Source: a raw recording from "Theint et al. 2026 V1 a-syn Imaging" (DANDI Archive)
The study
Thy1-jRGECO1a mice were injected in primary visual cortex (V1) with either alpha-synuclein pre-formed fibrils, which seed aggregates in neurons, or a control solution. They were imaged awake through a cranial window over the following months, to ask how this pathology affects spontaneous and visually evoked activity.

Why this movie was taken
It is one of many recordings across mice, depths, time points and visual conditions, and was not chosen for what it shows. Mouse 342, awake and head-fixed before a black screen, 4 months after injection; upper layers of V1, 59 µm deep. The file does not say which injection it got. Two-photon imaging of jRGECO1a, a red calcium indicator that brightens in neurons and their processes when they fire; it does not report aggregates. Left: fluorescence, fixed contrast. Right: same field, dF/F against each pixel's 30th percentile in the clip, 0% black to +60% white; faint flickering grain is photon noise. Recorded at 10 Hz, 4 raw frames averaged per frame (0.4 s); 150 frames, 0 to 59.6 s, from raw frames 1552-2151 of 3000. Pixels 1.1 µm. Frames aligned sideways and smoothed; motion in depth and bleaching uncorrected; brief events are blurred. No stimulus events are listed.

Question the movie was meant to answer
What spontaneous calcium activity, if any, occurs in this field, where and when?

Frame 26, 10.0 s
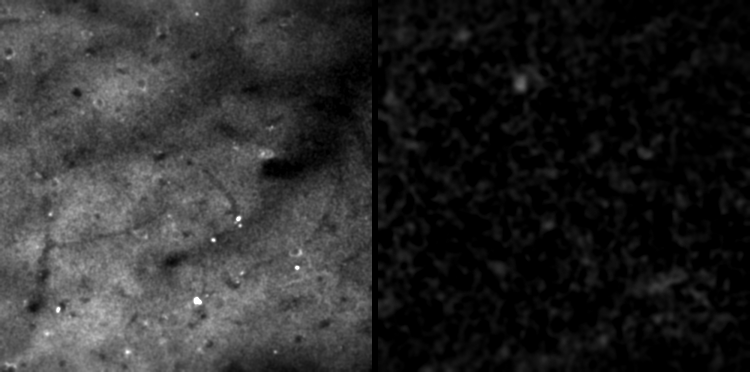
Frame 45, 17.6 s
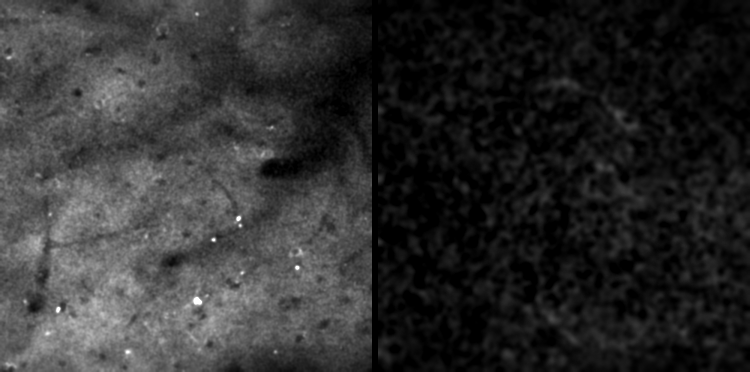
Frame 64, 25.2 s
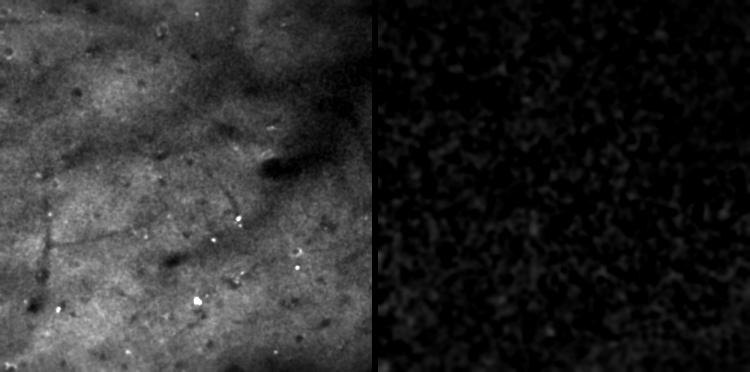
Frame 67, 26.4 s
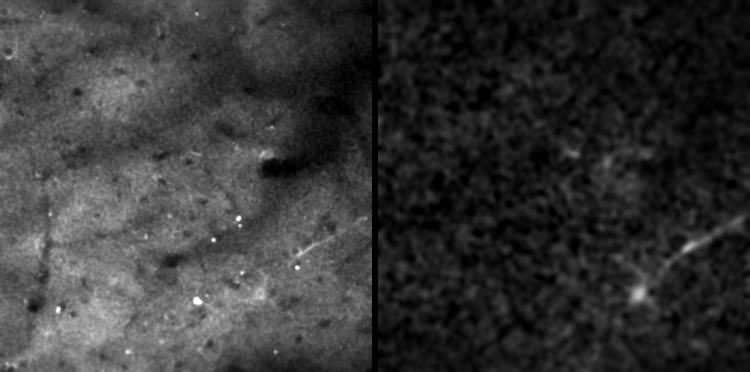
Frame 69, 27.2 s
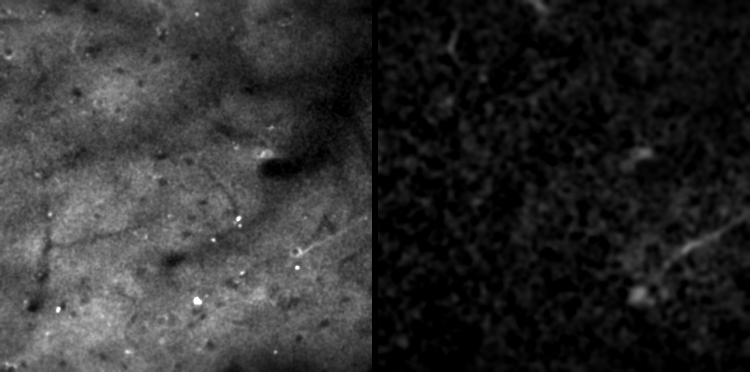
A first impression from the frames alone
Two distant structures rise repeatedly in the same frame. The frames show joint rises at 8.4, 51.6 and 56.4-57.2 s, the last reaching the top of the dF/F range in both. The upper one clears more slowly. The coupling is not strict: the upper site repeats at 10.0 s with little mid-field signal, and the mid-field structure is active at 28.8 and 40.8 s without the upper ring. That argues against two parts of one compartment that always spike together, and favours partly shared input or local dendritic gating (inference).

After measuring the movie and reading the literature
Two likely neurons sometimes brighten together
Two cell-body-like structures about 160 µm apart in a mouse's visual cortex brightened together in three of five events each within one minute, which chance or ordinary shared drive between two neurons could produce.

What cannot be tested comes first. There is no z-stack, cell marker, behaviour record or 10 Hz trace here, so neither cell type nor shared input is shown.

The observation holds. Two compact structures 160 µm apart brighten in the same 0.4 s frame in 3 of 5 events each: at 8.4, 51.6 and 56.4-57.2 s. In the last event they reach about 93% (upper) and 71% (mid) above baseline, and the upper clears more slowly. The fluorescence panel shows the same. In-plane shift is zero and few sites brighten strongly, so motion or scaling is unlikely. Averaging four raw frames hides any lag below 0.4 s and can make near-coincident events look simultaneous; it cannot create the two bright bodies. The excerpt, one minute of five, limits the event count.

Details change. At 28.8 s the signal comes mainly from a third body 30 µm to the left; another overlaps at 33.2 s. The mid site does fire alone in 2 of 5 events. The upper site is less independent: in its two remaining events, at 10.0 and 12.0 s, mid is weakly raised (z 2.0 and 2.7).

The upper site is a ring about 14 µm across with a dark centre, as expected of a soma with an indicator-free nucleus. The mid site is a body with tapering processes. With silent-upper mid events and no joining process, two different neurons are most likely (inference). Dendritic gating is then unnecessary. This line labels mainly projection neurons.

The pairing is not remarkable. For it: r 0.66-0.69, family-wise p 0.02 among 491 far pairs, above shuffles within brightness bins; mid is raised at upper onsets even without the big event, uncorrected for choosing the pair. Against it: without the big event the pair ranks about 20th of 491 and upper is not significantly raised at mid onsets. With onsets redrawn at matched brightness, some far pair shows three joint events in 14% (exact) or 78% (±1 frame) of draws. All 5 other movies have distant pairs about as strong; in 3 of 5 repeated joint pairs exceed shifts, in 2 of 5 they do not.

Coactive pairs in awake V1 are well described (PMC8376248), as are state- and subtype-dependent correlations in layers 1-3 (PMC9279161); nothing new is left. The source paper was unreadable and the injection unknown, so this says nothing about alpha-synuclein. The full 10 Hz recording could separate chance from shared drive.

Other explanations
1. Chance overlap of sparse firing plus one large joint event: about 50% likely for the apparent pairing, and compatible with two somata. For: 3 or more joint events for some far pair in 37% of shifts at ±1 frame, and in 14% (exact) or 78% (±1) of state-matched draws; the pair is ordinary without the big event. Against: 4% of shifts for exact frames, family-wise p 0.02 for r.

2. One cell's soma and process, or local dendritic gating: about 5%. For: no lag; in 5 of 5 upper events mid is at or above z 2.0, so a rule 'mid follows upper' is not excluded by the upper events. Against: 2 of 5 mid events with silent upper, two soma-like shapes, no joining process. A soma-dendrite pair in this movie ((263,295) and (307,248), 71 µm) gives r 0.79 with a visible link.

3. Mid site is a dendritic branch point of an unseen deeper neuron: about 10%. Its nucleus is not clearly seen.

4. Artefact (motion in depth, neuropil spill, scaling): under 3%. Neuropil changes reach only 10%, two or three compact sites brighten strongly, and the fluorescence panel shows it.

5. Gap junctions or a fibril effect: not testable; injection unknown.

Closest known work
Nearest: PMC8376248 (passages opened), coactive ensembles in spontaneous activity of awake mouse V1 layer 2/3, with coactive pairs tested by circular shift. Same: partly coactive pairs in V1. Differs: GCaMP6, many cells over weeks, deeper layer, blue screen. Left as new here: nothing beyond one more example pair.

PMC9279161 (passages opened): spontaneous correlations of interneurons in layers 1-3 of V1 depend on subtype and state. Differs: cell types and behaviour known.

PMC8643497 (passages opened): striatal fibrils raise pairwise correlation in S1 during whisking, not at rest. Differs: area, seeding site; injection unknown here.

PMC6181368 (passages opened): Thy1-jRGECO1a labels mostly projection neurons; GABAergic cells generally not accessible.

PMC5519560 and PMC6974354 (search openings only): coherent V1 neuropil, and strong soma-tuft coupling in layer 5.

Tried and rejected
- Solo mid events are only neighbouring cells: largely true at 28.8 s, false at 40.8 s.
- A linear field-wide rise explains the pair: partial r 0.68; within-brightness shuffles do not reach 0.69.
- One cell with a joining process: none seen.
- Same cells at 87 µm: fields did not register.
- Coupling stronger here than in the other movies: not so.
- Joint count alone as evidence of pairing: fails at matched brightness (14% exact, 78% ±1 frame).
- My first reading that each cell fires cleanly alone: only mid does (2 of 5); upper's two solos carry a weak mid signal.

